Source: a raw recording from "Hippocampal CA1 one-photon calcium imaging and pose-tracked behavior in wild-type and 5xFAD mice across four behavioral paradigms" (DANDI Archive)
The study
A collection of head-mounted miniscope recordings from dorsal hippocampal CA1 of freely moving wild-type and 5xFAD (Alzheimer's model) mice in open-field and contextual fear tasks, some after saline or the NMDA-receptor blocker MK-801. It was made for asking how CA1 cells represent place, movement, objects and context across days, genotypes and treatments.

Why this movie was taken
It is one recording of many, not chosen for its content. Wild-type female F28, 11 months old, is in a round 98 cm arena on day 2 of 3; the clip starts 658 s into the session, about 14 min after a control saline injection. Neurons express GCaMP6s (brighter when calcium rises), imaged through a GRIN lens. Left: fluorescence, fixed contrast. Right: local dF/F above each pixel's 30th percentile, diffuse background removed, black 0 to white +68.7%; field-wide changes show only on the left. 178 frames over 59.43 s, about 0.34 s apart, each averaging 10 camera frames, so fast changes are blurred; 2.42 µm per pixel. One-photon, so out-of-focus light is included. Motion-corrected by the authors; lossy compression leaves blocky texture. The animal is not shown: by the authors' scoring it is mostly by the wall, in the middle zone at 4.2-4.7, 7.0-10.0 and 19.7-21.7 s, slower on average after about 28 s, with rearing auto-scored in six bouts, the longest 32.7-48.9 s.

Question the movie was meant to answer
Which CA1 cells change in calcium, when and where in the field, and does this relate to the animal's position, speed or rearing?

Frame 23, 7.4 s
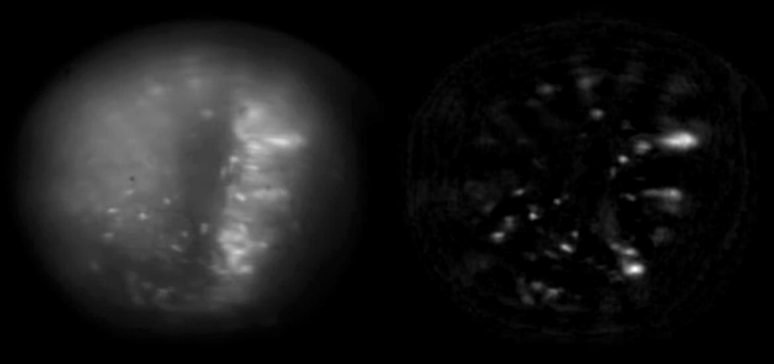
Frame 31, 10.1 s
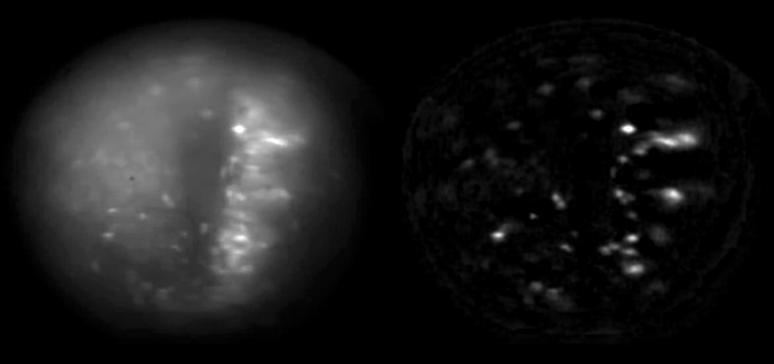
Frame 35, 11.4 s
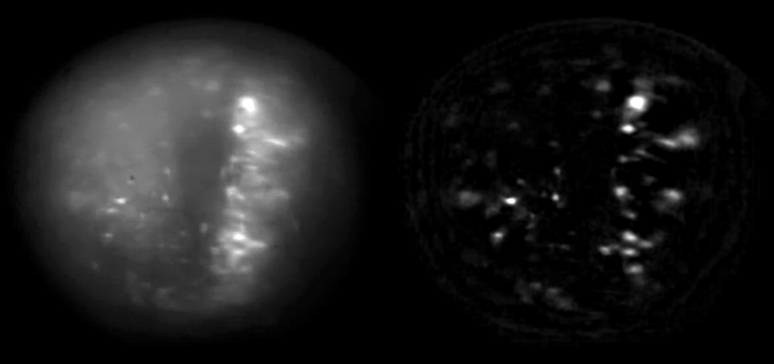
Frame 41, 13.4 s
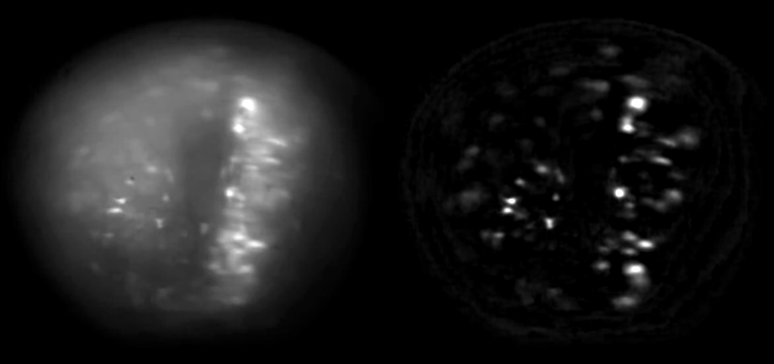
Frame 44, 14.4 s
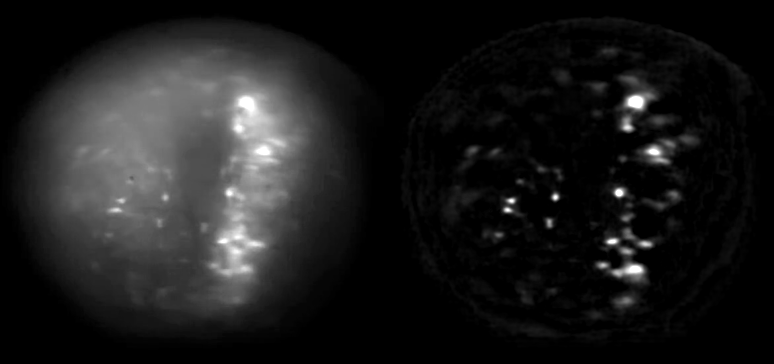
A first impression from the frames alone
One low-strip source stays raised for about 30 s while its neighbours turn over, then fades as the mouse slows. Seen: the site that switches on near 5.7 s is at the same position, and above its own baseline, in nearly every sheet frame from 6.7 to 37.3 s. It dims from about 29 s and is gone or nearly gone at 38.9 s. It spans two middle-zone visits, several rearing bouts and both zone exits. The notes describe turnover and do not follow this source. Established: a single burst reported by GCaMP6s cannot last 30 s, so calcium must be renewed. Inference: it could be a tonically firing, movement-related cell, an interneuron, a pyramidal cell with near-continuous bursts, several overlapping cells, or a cell with poor calcium handling. Its life roughly matches the mobile part of the clip, but one such transition proves nothing.

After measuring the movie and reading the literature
Repeated calcium bursts smeared by slow decay
A spot in the mouse hippocampus that seemed to stay lit for about 30 seconds shows four separate calcium rises stacked on a slow fade, and the day before the same spot went dark while the mouse was running.

The first reader noticed a compact source at the foot of the bright strip that seems to stay lit for about 30 s while its neighbours come and go, then fades as the mouse slows. The tests that would settle it, demixed traces and the whole session, are not available here. This is one site in one clip, plus one more clip of the same mouse.

The source is real. On the fluorescence panel it leaves its floor at 5.4 s and returns only near 43-45 s. Of 93 sites it has the longest stretch above half its peak, 16.8 s. The image barely moves and the left panel is not saturated there.

It is not steady. The right panel clips at this site through frames 41-82, which hides the structure. The left panel shows four rises, at 5.0-7.4, 12.4-14.1, 17.1-19.5 and 24.5-26.5 s. After the last, light decays with tau 6.6 s. The reader is right that calcium must be renewed, but few renewals are needed. With decay fixed at the day-1 value, input in four windows gives R2 0.994, matched by 0 of 300 random placements. The windows were picked from the trace.

The day-1 movie supplies that decay. It aligns to 0.1 px; the same place lights up with a matching footprint (r = 0.89) and decays with tau 8.6 s. Slow decay is common among bright sites: 20 of 75 fitted sites have tau of 6.6 s or more. Published AAV-GCaMP6s half-decays in cortex are shorter. Why is untested.

Some measurements go against a simple single-source account. The falls after rises 2 and 3 are slower, tau 14.0 and 10.5 s, so weaker continuing input, saturation or a second source is likely. Rises 3 and 4 have shifted maps, and NMF gives one or two sources depending on rank. With a faster assumed decay, half the inferred input falls between the rises.

A movement signal is not supported. On day 1 the mouse averaged 11 cm/s at 18-40 s, yet the site decayed to baseline, and its correlation with speed was 0.04. On day 2 it is 0.33, within circular shifts (p = 0.275). Field-wide rise rate also falls when the mouse slows, so the fade does not single this site out. Place tuning cannot be tested without the path.

'Neighbours turn over' is partly right: 3 of 11 nearby sites are also raised for 80-90% of the period. Long-lasting sites occur in 5 of 5 other movies.

Overlapping events on slow GCaMP6s decay are expected; a CA1 pipeline using the same vector subtracts them one by one. No paper of this dataset was found. This is an ordinary case.

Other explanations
- Second overlapping cell adding visible light: about 40% as a contributor, about 15% as the main cause. FOR: shifted maps of rises 3 and 4; a 5-part NMF splits the site into two alternating parts. AGAINST: a 3-part NMF gives one component over 5-43 s; rises 1-2 and the fades share one map.
- Near-continuous input between the rises: about 20%. FOR: slow falls at 14-17 and 19.5-24.5 s; with a published-like tau of 2.6 s half the inferred input lies outside the windows. AGAINST: day-1 decay of 8.6 s in the same place, although that fall could itself include continued input.
- Movement-driven cell: about 5%. FOR: the fade follows the last fast bin; rise-speed correlation ranks 7 of 94. AGAINST: trace-speed r = 0.33, circular-shift p = 0.275; inferred input p = 0.08-0.11. Day 1: r = 0.04, and at 18-40 s (mean 11 cm/s) it decays to baseline with 0.1-6% of inferred input.
- Interneuron: about 5%; discrete rises and full return to baseline argue against, but cell type was not tested.
- Over-expressing or unhealthy cell as cause of slow decay: about 15%, untested; it recovers fully and is active on both days.
- Aberrant calcium microwave: below 5%. Published waves are 200-300 um wide and travel; this site is about 28 um across (108 px at half-maximum) and stays put.
- Processing: averaging 10 camera frames (0.34 s) cannot make a decay of 6-9 s. Display clipping in the right panel did create the look of constancy. Motion or baseline artefact below 2%.

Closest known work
NEAREST: PMC8775446 (opened, passages): CA1 miniscope with the same vector name, AAV-DJ-CAG-GCaMP6s. It fits fast-rise, slow-decay events and subtracts each so later overlapping ones can be scored. Same: overlapping events on slow decay are expected. Differs: circular track, no 30 s source in the passages read. What is left as new: only the particular site and its slow decay.
- PMC4177405 (opened, passages): AAV-GCaMP6s half-decay 1.8 +/- 1.1 s in one cortical assay, 0.51 s in another. Same: viral GCaMP6s decay. Differs: cortex, two-photon; here half-time is about 4.6 s (day 2, end) to 6 s (day 1), from taus in checks.
- PMC9744181 (opened, passages): most CA1 cells sensitive to mobility in an open field. Same: mobility question. Differs: shuffling over 10 min sessions; GCaMP6f.
- PMC11265795 (opened, passages): plateau-like calcium microwaves after AAV-synapsin expression. Differs: large, moving.
- PMC8060029, PMC5138832 (opened, passages): GCaMP6 kinetics background.
- PMC6428725, PMC10808551, PMC6989659 (abstracts in search only): interneurons in locomotion, speed representation.

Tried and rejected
- Movement reading over two clips: not supported.
- Deconvolution at tau 3, 5 and 8 s: input looks nearly continuous at 3 s and collapses to four clusters at 8 s, so apparent continuity depends on the assumed decay.
- Window count with tau free: R2 0.448, 0.907, 0.982 and 0.994 for 1-4 windows, but best tau for the first three was 12-12.5 s, longer than measured.
- NMF with 3 and 5 parts disagrees on one source or two.
- Population: rise rate correlates with speed (r = 0.38, circular p = 0.006) and is lower after 28 s, in favour of a general mobility effect, but this is one minute and essentially one transition.
- The day-1 clip starts with the site already raised, so its first inferred input (33.8 at 0 s) is an edge effect.
- The automatic decay fit for the target in a check ran to the end of the clip; windowed fits are used instead.

